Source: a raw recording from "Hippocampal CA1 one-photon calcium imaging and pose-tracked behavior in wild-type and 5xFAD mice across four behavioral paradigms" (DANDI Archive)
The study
A collection of 201 sessions from 47 mice in three open-field paradigms and a contextual fear task, made for asking how CA1 cells represent place, movement, objects and context across days, genotypes and treatments.

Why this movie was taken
It is one recording of many, not chosen for what it shows. Wild-type male H09 (6 months) freely explores a 44 x 44 cm arena with four fixed objects, day 1 of 4. Dorsal CA1 is imaged through a GRIN lens with a head-mounted miniscope; GCaMP6s brightens as calcium rises. Left: fluorescence, fixed contrast. Right: local dF/F above each pixel's 30th percentile, diffuse background subtracted, black 0 to white +13.8%; field-wide changes show only on the left. The clip lasts 59.43 s, from 18 s into the session; 178 frames, each averaging 10 (about 0.34 s), so faster events are blurred. Pixels 2.12 µm. Motion-corrected by the authors; lossy compression leaves blocky texture. The behaviour camera is not shown. Scored visits: object 1, 6.0-7.0 s; object 2, 1.3-2.6, 8.3-10.5, 34.8-36.5 s; object 3, 30.3-30.9, 47.0-48.1 s; object 4, 22.2-23.7, 41.7-42.2 s. Mean speed 2-9 cm/s.

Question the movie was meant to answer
Where and when does local fluorescence change in CA1 during exploration, and does it relate to position, movement or object visits?

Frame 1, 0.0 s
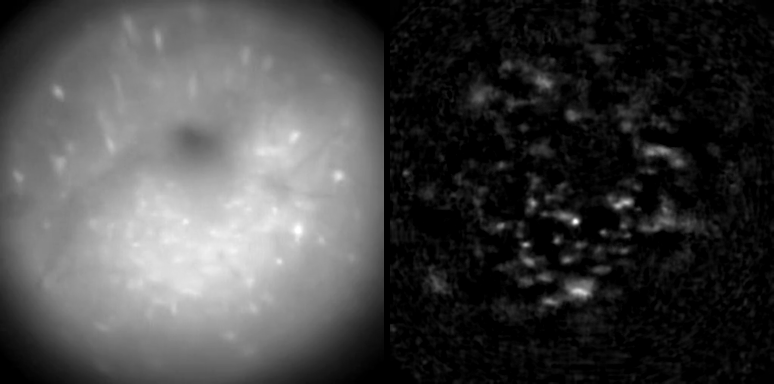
Dorsal CA1 is a thin sheet of closely packed pyramidal neurons, seen here from above through the GRIN lens. In other work, many of these cells fire in bursts when the animal crosses particular places, with firing also shaped by speed, objects and context, while local interneurons hold most cells quiet at any moment. Each burst lets calcium in through voltage-gated channels, and GCaMP6s brightens quickly but fades over a second or more, so the signal is a smeared trace of recent spiking. The recording asks whether such events line up with H09's position, movement or visits to four still-unfamiliar objects.

At this moment activity is sparse and scattered. Many compact, probably somatic sources stand out in the raw image within one densely labelled patch, but only a subset exceed their own baseline, one small spot most strongly. Broader, dimmer glows nearby are probably out-of-focus cells or neuropil, which one-photon imaging cannot cleanly separate. Dark lines crossing the tissue are likely blood vessels, shadowing the cells beneath.

No object visit is scored yet; the first, to object 2, begins at 1.3 s. Because the indicator decays slowly, these cells may have fired before the clip began, so one frame cannot tie them to place or behaviour.

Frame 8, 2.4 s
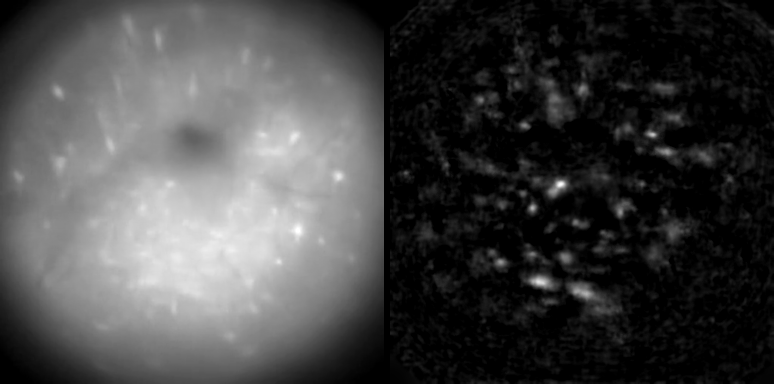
The active set of CA1 cells is turning over: a few neurons fall quiet while others start firing. The compact source that led at 0.0 s dims steadily and has nearly reached baseline by 2.4 s, as expected if its spiking stopped and calcium was pumped out while GCaMP6s slowly released it. Meanwhile a source bordering the dark zone brightens from about 1.3 s to become one of the strongest, and another at the far edge of the dense patch rises beside a neighbour that stays bright throughout. Both newcomers also appear in the raw image. Their climb over roughly a second suggests calcium summing over repeated spikes rather than one spike.

These rises overlap H09's visit to object 2 (1.3-2.6 s). The cells could be responding to the object, its location, or the movement of approach; one coincidence cannot separate these. The later object 2 visits, at 8.3 and 34.8 s, will test whether the same cells return.

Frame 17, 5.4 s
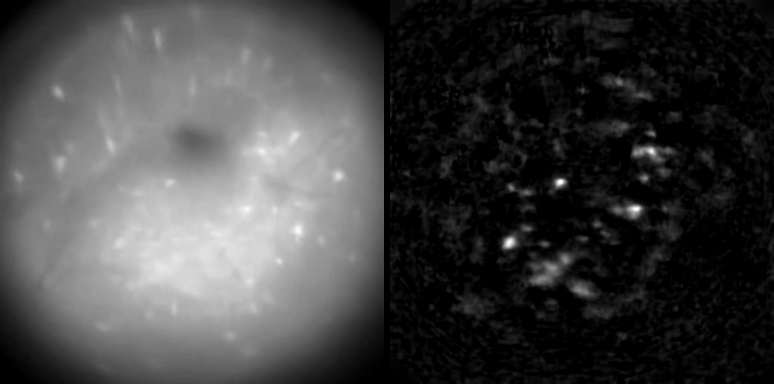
CA1 is handing activity from one group of cells to another between object visits. The neuron bordering the dark zone keeps brightening after the object 2 visit ends at 2.6 s, peaks around 3.4-4.0 s, then slowly fades. GCaMP6s is slow, but a rise lasting this long suggests that spiking continued after the visit, which weakens a pure object-contact explanation and fits a response to position or movement better. The pair at the far edge of the dense patch also fades gradually, the pattern expected as firing wanes and calcium is cleared.

Meanwhile, new sources switch on. One on the flank of the dense patch climbs from about 4.4 s, while another on its opposite side and a cluster beyond it brighten sharply between 4.7 and 5.4 s; the last two also stand out in the raw image. The cluster may be several neighbouring cells, or one cell with blurred processes. These rises precede the object 1 visit at 6.0 s. H09 averages only 2 cm/s at this time, down from 6, so slowing or the start of an approach could recruit them more easily than a long move to a new place, though this remains a guess.

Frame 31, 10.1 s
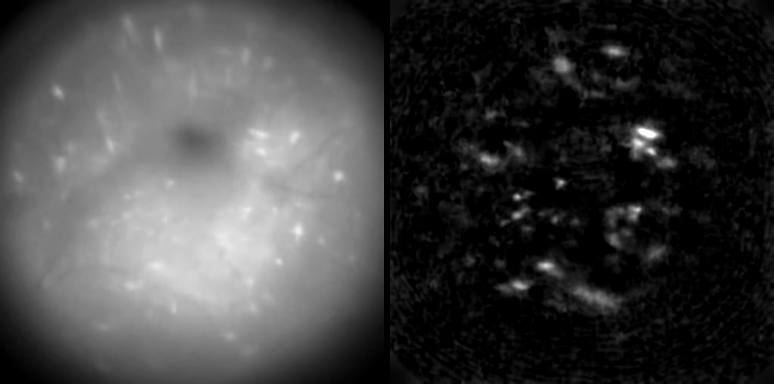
CA1 keeps turning over its active cells, and the second object 2 visit (from 8.3 s) does not bring back the clearest cell from the first. The neuron bordering the dark zone, which rose during that visit, only dims between 8.4 and 10.1 s. This weakens a simple object 2 response, though a different approach path or heading could also silence it. Sources near the far edge of the patch do brighten, but they lie roughly 40 µm from the nearest of the earlier pair, so these are different cells.

The cluster beyond the patch now looks like several neighbouring cells. One source peaks around 7.1-7.7 s and a neighbour joins it; a distinct source then switches on by 9.4 s and dominates at 10.1 s, in the raw image too, as the first wanes. Probably each is driven by its own inputs.

The flank neuron has faded by 7.7 s, while its counterpart opposite stays bright until about 9.4 s, too long for one brief burst, so it probably kept firing. A group of small sources emerges by 7.7-8.4 s, around or just before the visit's start, so approach or position could explain them equally well.

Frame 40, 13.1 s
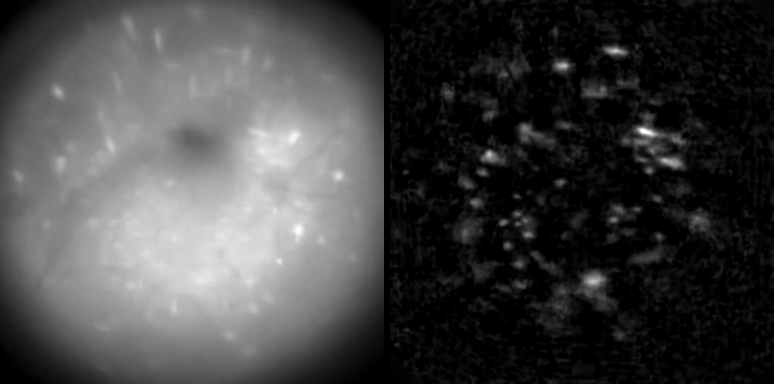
CA1 keeps reshuffling its active cells after H09 leaves object 2 at 10.5 s, with no further visit scored until 22.2 s, so object contact cannot be what drives the later newcomers. Two compact sources near the far edge of the dense patch fade smoothly from 10.1 s and are nearly lost by 12.8 s, as expected once spiking wanes and GCaMP6s releases its calcium. The elongated glow beside them, probably out-of-focus cells or neuropil, also breaks up, and a compact source emerges next to it around 12.1-12.8 s and strengthens to 13.1 s.

Far outside the patch, across the dark zone, two separate sources that began to rise near the end of the visit reach full strength around 11-12 s and hold it to 13.1 s, so probably they fire on well after contact.

In the cluster beyond the patch, the leading source dims but stays bright for three seconds, suggesting continued firing, while the neighbour that joined at 7.1-7.7 s brightens again from about 12.1 s. These staggered handovers would fit cells tuned to successive places along H09's path, but changes in speed or heading, or internally generated sequences, could produce them too.

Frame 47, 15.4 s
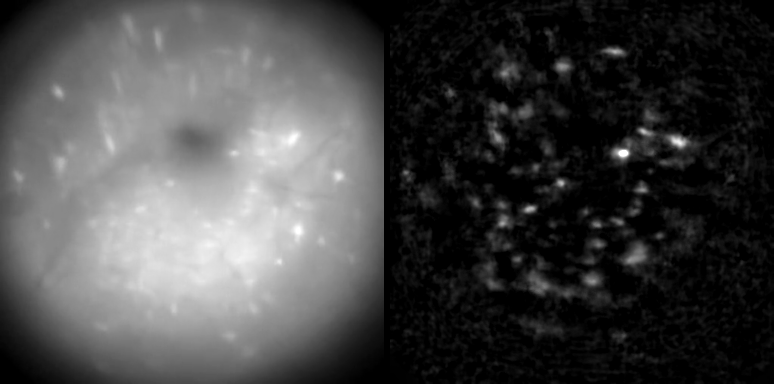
CA1 again passes activity between neurons with no object visit scored, so the handovers continue without object contact. A strip of tissue inside the dense patch lights up abruptly at 13.8 s, then within a second shrinks to one compact source that peaks around 14.1-14.8 s and fades by 15.4 s. The strip is probably several neighbouring cells with blurred neuropil, briefly active together; the compact source is probably one neuron that fired more strongly. The tissue shifts sideways by far less than a cell's width, so lateral movement does not explain the fleeting broad part.

As that source wanes, a neuron at the edge of the dark zone switches on. It is absent at 13.7 s, clear by 14.8 s and dominant at 15.4 s, in the raw image too, so repeated spikes are probably adding calcium. It is not the neuron of the first object 2 visit, which lies about 150 µm away along the same border and, at 15.4 s, is itself only starting to brighten again.

In the cluster beyond the patch, the leader dims while a further neighbour, rising from about 13 s, overtakes it by 14.7 s, supporting separate cells with different drive. H09's changing position or movement could explain this order, but without the track neither can be tested.

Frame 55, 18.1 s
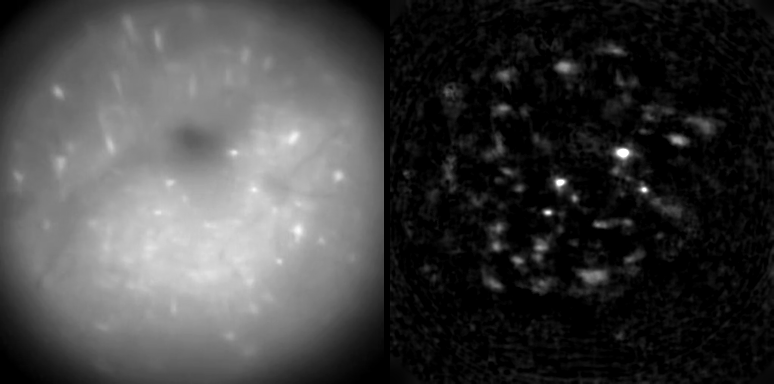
CA1 now adds active neurons to those already firing rather than simply handing over, and one of them is an old acquaintance firing without any object visit. The neuron bordering the near margin of the dense patch, the clearest cell of the first object 2 visit, had faded to about a third of its peak by 15 s; it climbs again to a peak at 16.4-17.0 s, slightly stronger than before. A second event with no contact shows that object 2 is not needed to drive it, so a place, a movement or an internal state is likelier. Another cell across the patch is clear by 16.4 s, and a third emerges at 16.8-17.1 s and is strong by 17.8 s. All three are compact in the raw image too, so they are probably separate somata.

The neuron at the edge of the dark zone stays bright from 15.4 to 18.1 s, too long to be one brief burst decaying, so it probably keeps spiking. The first two newcomers dim slightly by 18.1 s, as expected if their firing is slowing. Overlapping place fields would explain this co-activity, but H09 also slows, from about 5 to 3 cm/s, which could contribute.

Diffuse raw glow also weakens after about 16 s, inside and outside the patch, so it is a field-wide change rather than a loss of these cells' signal.

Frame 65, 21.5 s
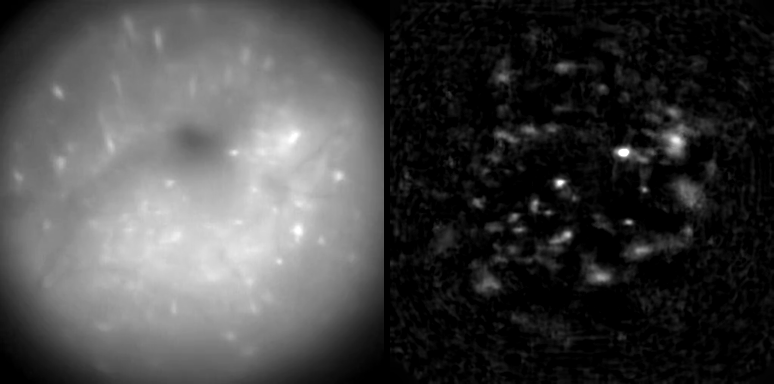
CA1 keeps a few neurons active while the cells around them turn over, still with no object visit scored. The neuron at the edge of the dark zone has stayed bright for over six seconds. The display is saturated, but the raw image shows it peaking at about 27% above its quiet level near 16-17 s and easing to about 22% by 20-21.5 s. Isolated events in this recording usually halve in 2-4 s, so so slow a decline means continued spiking. H09 moves at 3-6 cm/s throughout, covering roughly 25 cm, so one long pause cannot account for it; a wide place field could.

Of the three cells that joined it, one fades from 19.8 s and another dims over the interval, while the third, the neuron from the first object 2 visit, stays bright to 21.5 s, so it too is probably still firing. Two compact sources in the dense patch peak around 18.8-19.4 s; one wanes by 19.8 s, the other more slowly.

From 20.4 s, a source beyond the dark-zone neuron strengthens, and by 21.5 s it sits within a broad glow that is also clear in the raw image, probably several cells plus neuropil recruited together. This precedes the object 4 visit at 22.2 s, so approach or position could drive it, but contact cannot have started it.

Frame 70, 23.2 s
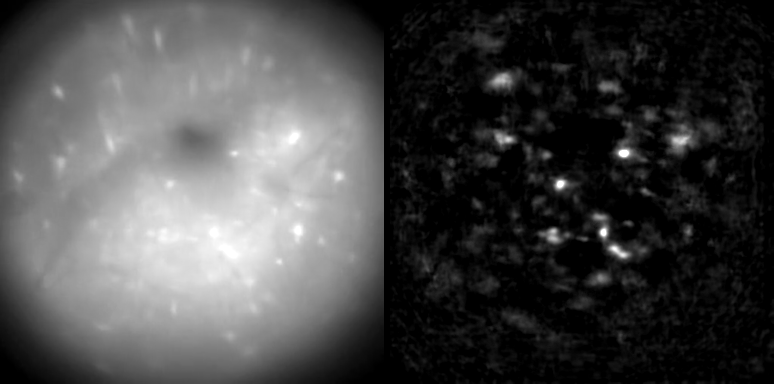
CA1 recruits a tight group of cells inside the dense patch as H09 visits object 4 (22.2-23.7 s). A faint glow appears there at 22.2 s and spreads by 22.5 s. By 22.8 s it resolves into a bright compact source, probably one soma, beside an elongated source that is probably two touching cells. All are bright in the raw image too. Unlike the earlier broad glow, this group emerges with the visit, so object 4 could drive it, but place or slowing to investigate fits equally well; the 41.7 s visit offers a test.

Diffuse raw fluorescence also rises from about 22.2 s by several percent. Because it rises across the whole field and not only in the patch, summed neuropil activity, blood flow and movement are all possible sources.

The dark-zone neuron remains bright through the approach and visit, so its firing is not specific to contact. The compact neuron across from it, active since 16 s, also simply holds its level, while the broad glow beyond the dark-zone neuron wanes, and a source far from the patch brightens by 23.2 s.

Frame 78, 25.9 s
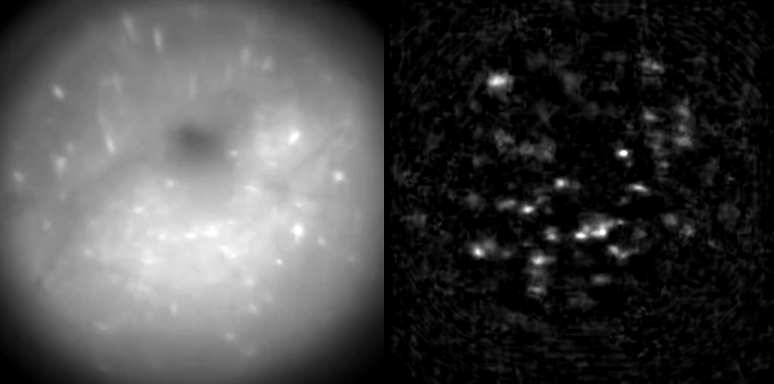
CA1 shifts activity across the dense patch as H09 leaves object 4 at 23.7 s. The core of the compact source recruited during that visit does not dim with departure: in the raw image it stays near its peak to about 25.4 s, while the glow around it shrinks. That is sustained firing for over a second and a half beyond contact, not passive indicator decay. Its elongated partner peaks at about 24 s and then fades, so those cells probably fired slightly past contact too, favouring place or movement over touch alone.

New cells join in sequence. A source on the patch's flank emerges at 23.5 s, peaks around 24.2-24.5 s and then wanes; another inside the patch is clear by 24.2 s, and a third, toward the dark zone, rises at 24.8-25.5 s. By 25.5 s sources light up beside the object 4 cell, and by 25.9 s they form a bright row, in the raw image too, probably several neighbouring somata with blurred neuropil. With no visit scored, a new position or change in speed could recruit them.

Both compact neurons bordering the dark zone dim, the long-active one from about 22% to 14% above its quiet level, suggesting their long firing is finally slowing.

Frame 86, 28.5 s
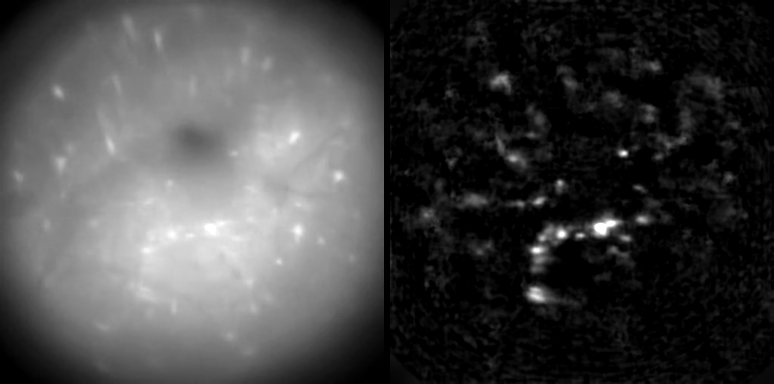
CA1 concentrates activity along a curved band of the dense patch as H09 moves between scored visits. In the row that lit up at 25.9 s, one compact source becomes dominant by 26.2 s and stays bright to 28.5 s, so that cell probably keeps spiking. A source at the patch's far edge, away from the dark zone, strengthens from 26.9 s. A cluster at the row's end then brightens, and by 28.2 s a bright cell links the two into an arc, also traceable in the raw image.

The separate onsets suggest several neurons, but CA1 neighbours do not generally share place fields (PMC12933062). So neat a contour, around a smooth interior, could partly reflect a tissue edge shifting in focus, especially as the patch's diffuse raw glow falls after about 27 s.

Elsewhere, the flank source fades, and a neuron toward the dark zone peaks around 27.2 s as its neighbour wanes. The long-active dark-zone neuron is still detectable but keeps declining, to about 10% above its quiet level by 28.5 s, as expected if its firing is winding down.

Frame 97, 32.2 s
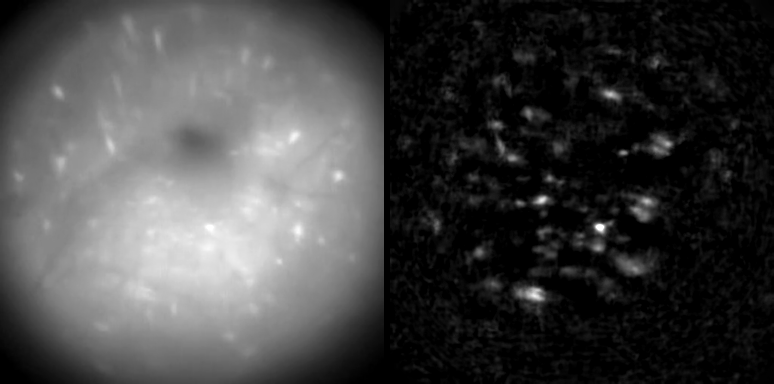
CA1 breaks up the curved band of activity and redistributes it across the sheet, with little that is specific to the object 3 visit (30.3-30.9 s). The arc's members fade unevenly: the dominant neuron stays bright while its elongated partner dims, and the source at the patch's far edge also persists. These different rates support several separately driven cells. The contour dissolves as diffuse raw fluorescence returns around 31.6-32.2 s, however, so changing focus or background may still have sharpened it.

A group beyond the dark-zone neuron brightens by 29.2 s and peaks around 29.9-30.2 s, and a distant source strengthens alongside it; both precede contact. A row inside the patch is brighter by 30.2 s, and one of its sources strengthens further by 31.6 s. Approach, place or a change in speed could explain these rises better than touch alone.

After the visit, broad glows appear on the patch's flank, probably out-of-focus cells and neuropil. The long-active dark-zone neuron dims but remains detectable, perhaps firing less.

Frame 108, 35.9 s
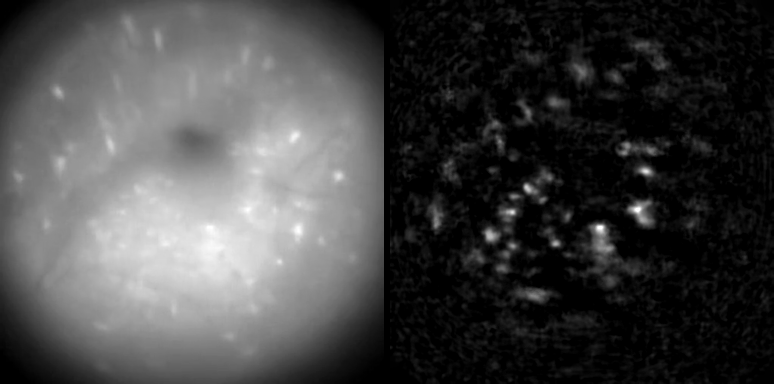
CA1 recruits a scattered set of cells as H09 approaches and then visits object 2 (34.8-36.5 s), but the recruitment starts before contact. Several small sources, probably separate somata, appear along one flank of the dense patch by 34.2 s; one peaks around 34.6 s, and others keep joining to 35.9 s, in the raw image too. They look like the small group of the 8.3 s visit but occupy different positions, and across the field the cells rising in the three object 2 visits hardly overlap, so the object does not recall a fixed set. The patch's raw texture also sharpens slightly, so focus may add to the effect.

A compact source beyond the dark zone switches on only during the visit, clear by 35.3 s and brighter by 35.9 s, so it is a better candidate for contact. A branched source nearby, probably adjoining cells, strengthens from 31.5 s and stays bright, so contact cannot have started it. Its core sits on the cell that fired from 5 to 11 s, around the object 1 visit, so it is not tied to one object.

The arc's dominant neuron persists throughout, while its elongated partner and the flank's broad glow fade, consistent with independent drive.

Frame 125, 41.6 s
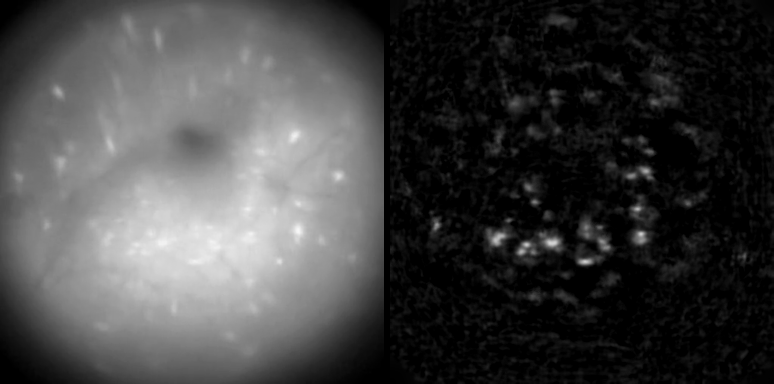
CA1 carries some activity well past the object 2 visit, then recruits a new row of cells as H09 reaches object 4. The compact source beyond the dark zone, which I called a better candidate for contact, stays bright and even climbs again to its highest level near 39.8 s, over three seconds after the visit ended. That renewed rise cannot be GCaMP6s decay, so place, movement or a lasting internal state now looks likelier than touch.

The flank group mostly fades by 38.9 s, leaving one compact source that also wanes. In the arc, the dominant neuron dims by 37.9 s as two neighbours brighten; one peaks around 39.6 s and the other stays active, supporting separately driven cells.

One source inside the patch is clear by 40.6 s, before object 4 contact at 41.7 s, and by 41.6 s several more form a row, in the raw image too. Approach or position could explain this start. The row is not the 22.2 s group: the compact cell and its elongated partners, the strongest of that visit, are near their quiet level, and only a weaker neighbour appears in both.

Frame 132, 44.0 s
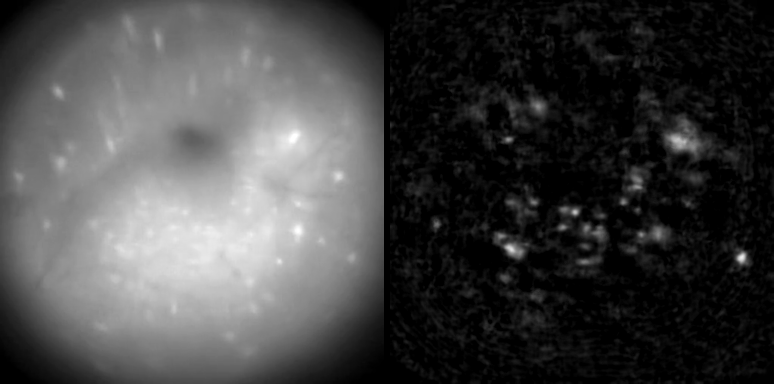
CA1 turns over much of its active set as H09's brief object 4 visit ends (42.2 s), and contact does not recruit the group it seemed to at 22.2 s, whose main cells stay quiet. The row that formed before this visit stays bright to 42.0 s, then loses most members by 43.0 s, while a neuron at one end strengthens by 42.3 s and persists to 44.0 s, so it probably keeps spiking. This weakens a simple object 4 response, though half a second of contact is a thin test. The raw texture hardly changes while the row fades, so waning firing explains its loss better than a focus shift.

New activity follows contact. A compact source far outside the patch, probably one soma, is faint at 43.0 s, clear at 43.3 s and bright by 44.0 s. A broad glow builds around a neuron beyond the dark zone from 43.0 s, in the raw image too, probably combining that cell with out-of-focus neighbours or neuropil. Small sources inside the patch join by 43.6-44.0 s. H09 is moving at its fastest, 8-9 cm/s on average, from 40 to 44 s, so a new location or departure movement could drive these rises.

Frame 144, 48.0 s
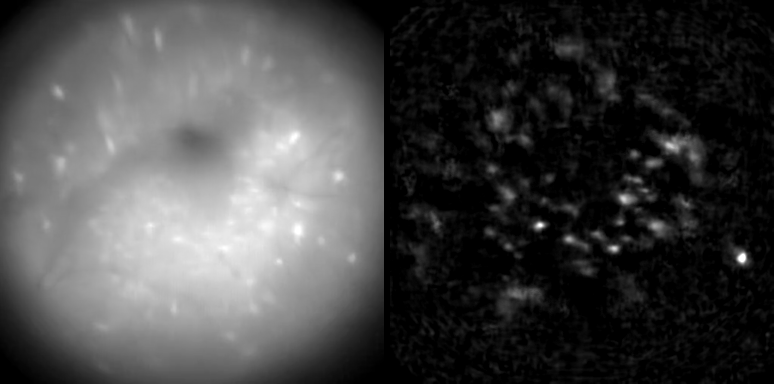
CA1 changes its leading cells before H09 reaches object 3 (47.0-48.1 s), then recruits a few more during the visit. The neuron beyond the dark zone strengthens within its broad glow, stays strong at 45.3-46.7 s, then fades as the visit begins, so contact cannot explain its firing. Two adjacent sources at the patch margin facing it switch on in turn, one by 44.1 s and the other by 44.8 s, before both wane, suggesting separate neurons with overlapping drive. The second is the margin neuron that also fired at 16.7 s, far from any scored visit, so it is not tied to an object.

Inside the patch, one compact source climbs to a peak around 46.7 s and persists, also before contact. The distant soma stays bright throughout, probably still spiking, whereas the former row's end neuron fades, so its sustained firing has probably waned.

From 47.5-47.8 s, after contact begins, new sources appear beside the fading pair and deeper in the patch, also in the raw image. The deeper one occupies, to within a few micrometres, the site of a cell recruited at object 4 at 22.4 s but absent at the second object 4 visit. One cell joining at two different objects argues against object identity; slowing, approach or nearby places could recruit it.

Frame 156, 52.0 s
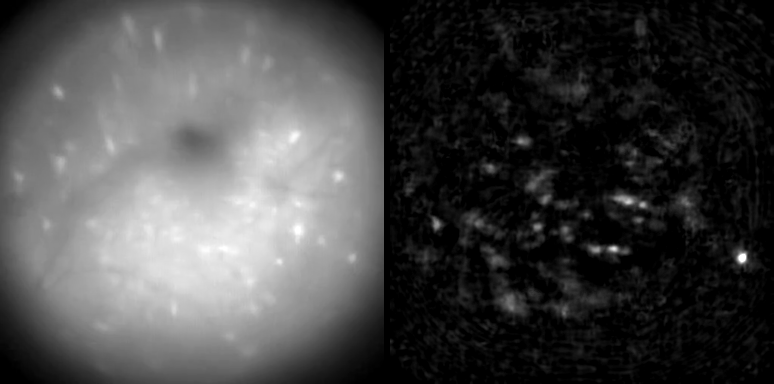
CA1 lets the activity recruited around object 3 wind down while a few cells carry on and new neighbours join, with no visit scored after 48.1 s. One compact neuron deep in the patch, recruited during contact, peaks near 48.7 s, then falls to just over half over about three seconds. That is within the usual decay range of this recording, so a single burst could explain it, and object 3, its location or departure all remain possible. The sources at the margin facing the dark-zone neuron fade more gradually.

A second patch neuron, the one recruited earlier at object 4, keeps climbing to about 49.8 s and stays bright to 50.7 s, well after contact, so it probably keeps spiking; a neighbour joins it by 51.4 s, also in the raw image. The first neuron gains a partner too. The tissue holds still to well under a cell's width and the distant soma stays compact, so these are added cells rather than stretching. That soma has now been bright for almost nine seconds, across the visit, so its firing is not contact-specific.

A broad glow at the patch's far edge builds by 48.7-49.4 s and wanes by 52.0 s, probably out-of-focus cells or neuropil.

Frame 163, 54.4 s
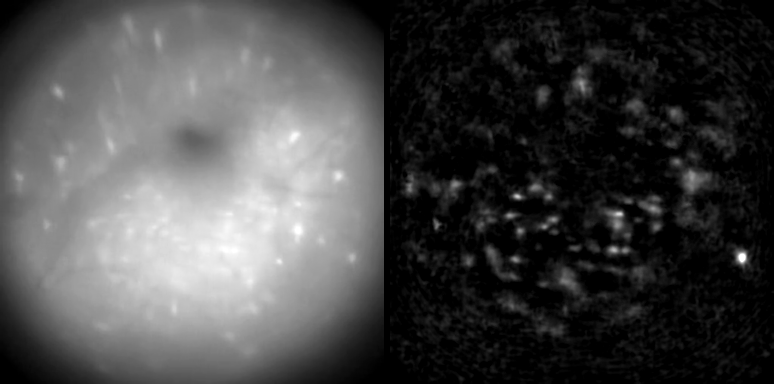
CA1 spreads activity from two small groups to many weaker sources, with no object visit scored. The first neuron's elongated group deep in the patch fades by 53.7 s. In the second group, one member dims from 52.7 s while the brightest and its neighbour persist to 54.4 s, which supports separate cells with different drive.

On the far side of the dark zone, a source rises from 52.4 s and is clear by 52.7 s, and a broad glow on the patch's flank builds by 53.1 s. Both last to 54.4 s, so some firing probably continues; the glow may include out-of-focus cells. Small sources then dot the patch, and between the two groups a compact one appears by 54.1 s and broadens by 54.4 s.

A new place or speed could recruit these cells, but the patch's raw texture sharpens as its diffuse glow falls, so focus may exaggerate the spread. The distant soma remains bright after about 11 s, probably still spiking.

